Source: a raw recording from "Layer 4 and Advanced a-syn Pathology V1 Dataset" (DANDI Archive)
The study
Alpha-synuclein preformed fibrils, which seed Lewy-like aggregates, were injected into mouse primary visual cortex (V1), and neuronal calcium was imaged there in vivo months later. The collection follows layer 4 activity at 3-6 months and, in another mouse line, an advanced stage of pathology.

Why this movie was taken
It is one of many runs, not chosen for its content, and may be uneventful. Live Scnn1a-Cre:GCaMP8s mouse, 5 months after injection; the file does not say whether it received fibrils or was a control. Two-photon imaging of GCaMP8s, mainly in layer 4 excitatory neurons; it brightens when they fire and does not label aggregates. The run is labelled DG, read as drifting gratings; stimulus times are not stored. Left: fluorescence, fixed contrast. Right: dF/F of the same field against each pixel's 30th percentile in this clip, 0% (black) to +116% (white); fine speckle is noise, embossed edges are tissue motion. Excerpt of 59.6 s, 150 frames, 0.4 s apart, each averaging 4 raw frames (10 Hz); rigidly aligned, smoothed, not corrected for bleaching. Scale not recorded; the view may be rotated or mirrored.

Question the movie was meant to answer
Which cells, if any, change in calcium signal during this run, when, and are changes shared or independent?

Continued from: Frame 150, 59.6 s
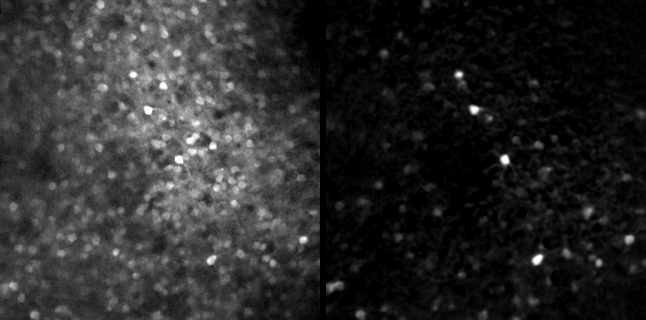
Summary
Layer 4 excitatory neurons combine thalamic and recurrent input, and inhibition usually keeps their firing sparse. GCaMP8s reports the calcium that enters as they spike. Here, small scattered ensembles kept replacing one another, often in shared volleys. About thirty cells were active at 0.0 s and about forty by 2.4 s, and smaller volleys followed near 6, 8 and 10 s. The most sustained activation ran from 15.2 to 16.8 s. Activity then fell into a lull by about 21 s, broken by a brief volley at 22.0-22.4 s.

A scattered set switched on at 25.2-25.6 s and narrowed to a few strong responders by 26.8 s, one of which fired a second bout near 31 s. Shorter volleys came at 35.2 and 38.8 s, with near silence between them, and others at 43.6 and 46.4 s. Two overlapping volleys at 49.2 and 50.4 s included a compact trio, and its brightest member lasted beyond 53 s. Others followed at 54-57 s, and three neurons rose in turn at 58.4-59.2 s.

Diffuse neuropil signal usually rose with these volleys or one 0.4 s step before, and fell before the somata. This fits shared synaptic drive converted into selective spiking. Labelled but inactive somata brightened proportionally less than the neuropil, which argues against a simple gain change, and several of the rises came with steady tissue texture.

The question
The movie answers this partly. It clearly shows many individual neurons changing, with activity both shared and independent. Shared recruitment is best seen at 5.6-6.0, 25.2-25.6, 38.4-38.8, 49.2-50.4 and 54.0-54.4 s. Independence shows in the replacements at 11.6-17.2 s, in touching or adjacent neurons that diverge at 26.0 and 47.6 s, and in the staggered decays at 28-34 and 50.8-52.8 s. Many labelled cells showed no clear change within a given episode.

Neuropil sizes are less certain where the tissue moved, especially at 15-17, 26, 46.4, 49.2 and 52.4 s. Without stimulus times, responses to gratings cannot be separated from spontaneous or arousal-related firing. A spontaneous-activity run from another mouse in this dataset shows similar diffuse rises and sparse volleys, so the pattern does not require gratings. With treatment unknown and no aggregate label, nothing here can be attributed to alpha-synuclein.

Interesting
1. Diffuse signal led most somata at 25.2, 34.8, 38.4 and 48.8 s, but rose at 52.4 s without a clear volley. Network drive may often stay below spike threshold; in layer 2/3 of mouse V1, neuropil activity is likewise coherent over at least 200 µm and more strongly correlated than cells are with each other [PMC5519560]. Confidence is moderate, because the falls are very fast and some episodes include motion. A static reference fluorophore, faster multiplane imaging, pupil and running records, and stimulus times would test it.

2. Some neurons stayed raised for many seconds: the compact central cell until about 30 s and the upper-edge cell from about 44 to 54 s, with fluctuations. The elevation is fairly certain; its cause is not. Persistent spiking, slow calcium clearance or altered excitability could explain it. Elevations of about 10 s also occur in other runs of this dataset. Targeted electrical recording during imaging, then aggregate staining of the same cells in treated and control mice, would separate these causes.

3. Neurons changed partners between episodes: only two of the trio rebounded strongly at 50.4 s, and neighbours around the peripheral gap diverged after 57.6 s. Flexible ensembles or different tuning could explain this. The divergence is clear, but its meaning is a guess. Repeated identical gratings, with orientation tuning measured per cell, would test it.

